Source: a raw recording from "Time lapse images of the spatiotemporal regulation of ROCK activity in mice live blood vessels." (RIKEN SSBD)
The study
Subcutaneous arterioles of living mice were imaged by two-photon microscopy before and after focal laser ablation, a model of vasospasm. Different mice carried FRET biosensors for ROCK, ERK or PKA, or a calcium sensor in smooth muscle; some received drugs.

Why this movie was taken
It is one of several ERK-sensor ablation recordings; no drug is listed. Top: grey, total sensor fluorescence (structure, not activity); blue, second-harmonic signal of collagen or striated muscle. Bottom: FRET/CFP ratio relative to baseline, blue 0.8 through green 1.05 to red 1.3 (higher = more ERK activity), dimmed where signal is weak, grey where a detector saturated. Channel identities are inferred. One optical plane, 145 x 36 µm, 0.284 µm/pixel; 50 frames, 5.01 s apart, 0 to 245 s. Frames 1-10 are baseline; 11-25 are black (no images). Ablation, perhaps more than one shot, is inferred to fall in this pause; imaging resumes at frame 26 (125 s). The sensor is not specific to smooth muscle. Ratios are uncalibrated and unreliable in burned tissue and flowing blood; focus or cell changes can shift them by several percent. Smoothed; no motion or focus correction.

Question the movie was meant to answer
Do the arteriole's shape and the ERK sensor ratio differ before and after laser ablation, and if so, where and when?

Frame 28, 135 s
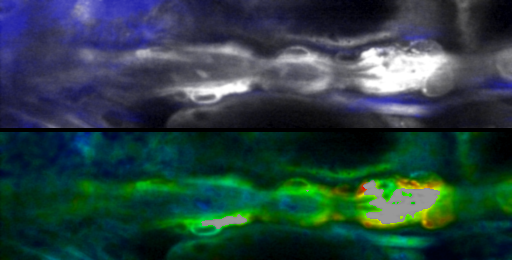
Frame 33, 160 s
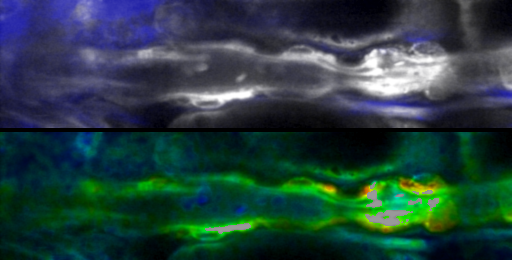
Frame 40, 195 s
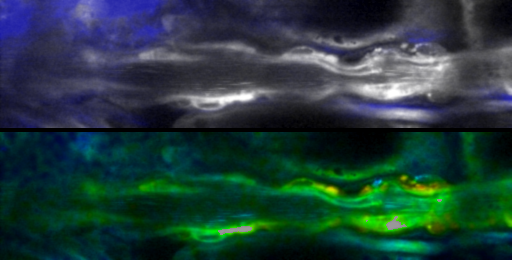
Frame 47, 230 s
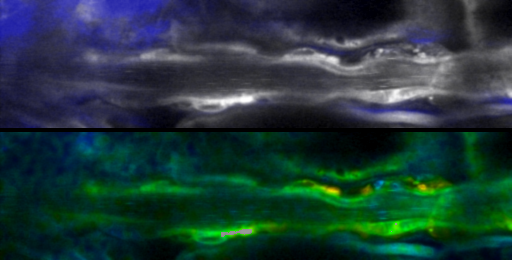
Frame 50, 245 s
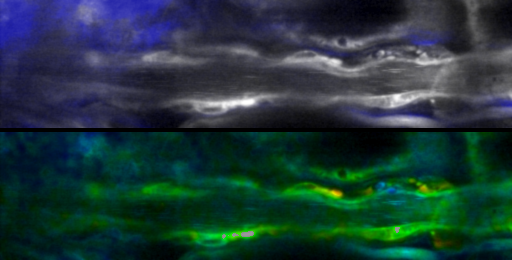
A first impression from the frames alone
One small wall patch switches to a high ERK ratio after the wound rim and holds it while the rest fades. Seen: the patch is near baseline at 125-135 s, distinctly high from about 145 s, and still near 1.2 at 245 s. Over the same period the lower and left rims fade and the vessel relaxes. Unlike the left rim it does not border saturated pixels, so detector compression explains it poorly. Inference: a surviving mural cell may activate ERK later than the rim, from stretch or from signals released by its dying neighbour. It could also be a cell already activated in the hidden gap that slid into the plane. ERK pulses elsewhere usually last many minutes, so persistence is the expected behaviour and the fast-fading rim is the odd one.

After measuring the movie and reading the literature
A bright high-ratio wall patch appears beside wound
In one of four recordings, a tiny spot of vessel wall beside a laser wound takes on a high ERK-sensor reading and keeps it for at least 85 seconds, but its centre also becomes about two-thirds brighter as the wall reshapes, so movement of material already reading high may explain it rather than a cell switching on.

The tests that would show a cell switching ERK on (z-stack, raw channels, dead sensor, MEK inhibitor) cannot be run here, and the one that could be approximated, opposite movement of FRET and CFP, came out against it.

After laser injury this arteriole clamps down and reopens. As it reopens, one small piece of upper wall, between healthy segment and wound, shows a high ERK-sensor ratio. This is one patch in one of four movies.

The patch is real. Its ratio is 1.07-1.09 at 125-135 s, reaches 1.15 at 150 s and holds at 1.175 ± 0.015 from 160 to 245 s without clipped pixels. Equally bright wall elsewhere stays below about 1.13. Persistence is confirmed; uniqueness is weaker, because the right flank and upper rim also end near 1.15 while the lower rim mostly fades.

The switch is not established. As the ratio rises, the patch centre brightens 64% (r = 0.96). Rebuilt FRET rises about 70%, but CFP also rises nearly 60%; a sensor changing state in a fixed cell should trade one for the other. The wall moves about 2.5 µm during onset, and no separate body is visible there before frame 29. A hollow profile next door already reads 1.20 in the first post-wound image. The simplest account is that already-high material entered the plane or concentrated in it as the wall relaxed (inference, about 55%).

Several measurements cut against that account. Over a wider box, total brightness changes much less than at the centre. The hollow cell has faded by frame 29, before most of the patch's gain, so it is a poor source. And of six tracked wall points that brightened by over 20%, only the two inside the patch gained more than 0.05 in ratio (all). Delayed activation with a change of shape therefore remains possible (about 27%), as does an injury effect on the sensor (about 13%).

None of three sister movies repeats a delayed, persistent patch. 200625_06 comes nearest, with a wall stretch flickering to 1.17-1.21 in frames 32-37 beside clot and then falling. 200625_07 has a more switch-like perivascular cell, FRET up 29% and CFP up 4%, though from below baseline.

True activation would be unsurprising. In zebrafish, muscle cells beside a laser wound activate ERK in 2-4 min (PMC6170801), and vessels next to an ablated one follow within 15 min (PMC8175085). Only the setting, a mouse arteriole, would be new. The record does not mention the patch, and the source paper was not found.

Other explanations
(a) True delayed ERK activation in a surviving cell at frames 28-33, with shape change: about 27%. For: sustained plateau, no clipping, box-total brightness only modestly changed, brightening elsewhere does not raise the ratio, and known 2-4 min kinetics beside laser wounds (PMC6170801). Against: FRET and CFP rise together at the centre; no continuous object can be followed through onset. A more switch-like event exists in 200625_07 (FRET +29%, CFP +4%), though it starts below baseline.
(b) Injury artefact of sensor or optics (burned-tissue emission, pH, heat, bleed-through): about 13%. For: it flanks a wound. Against: unsaturated, stable for 85 s. Needs a dead sensor to exclude.
(c) Noise, decoding, or drift: about 5%. Unrelated wall drifts only 1.01 to 1.04 and adventitia falls to 0.96; no baseline blob above 1.15 in the main movie.

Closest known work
Nearest: PMC6170801 (opened at passages): muscle cells beside a laser wound become ERK-active within 2-3 min, peak near 4 min; farther ones respond later or not at all. Same: timing, selectivity. Differs: zebrafish skeletal muscle, translocation reporter.
PMC8175085 (opened at passages): laser vessel wounding in zebrafish raises endothelial ERK at once in the ablated vessel, more slowly in adjacent vessels, comparable by 15 min. Differs: species, reporter.
PMC4337632 (opened at passages): ERK FRET mouse; waves from skin wounds at 1.4 µm/min. Differs: epidermis, slower.
PMC5112504 (opened at passages): ERK FRET mouse bladder; raised pressure activates urothelium, not smooth muscle. Bears against simple muscle stretch.
PMC9162487 (opened at passages): cyclic stretch activates ERK in cultured airway smooth muscle. Differs: in vitro, no wound.
PMC7383902 (opened at passages): review; no such vessel experiment in the passages.
Left as new, if real: only the setting, a single patch in a living mouse arteriole wall.

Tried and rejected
Tests the switch claim needs but that cannot be run here: z-stack, raw detector channels, dead sensor, MEK inhibitor, muscle-specific sensor.
Could processing have made it? One plane, so no projection; smoothing and out-of-plane light can mix neighbours and could contribute to the onset, and hidden frames 11-25 conceal the start. They do not easily make an 85 s plateau.
Intensity dependence: rejected, equally bright wall stays below about 1.13, and brightening points outside the patch do not gain ratio. Saturation spill: none in the patch window. Noise: no main-movie baseline blob above 1.15. Whole-field drift: too small. Detector shift: ratio peak lies 1-3 px above the brightness peak, undecided. Linear FRET-CFP mixing: fits but does not discriminate. Hollow cell emptying into the patch: timing speaks against it. No separate bright body is visible at the expected place in frames 26-28, so the onset of one identified object could not be tracked.

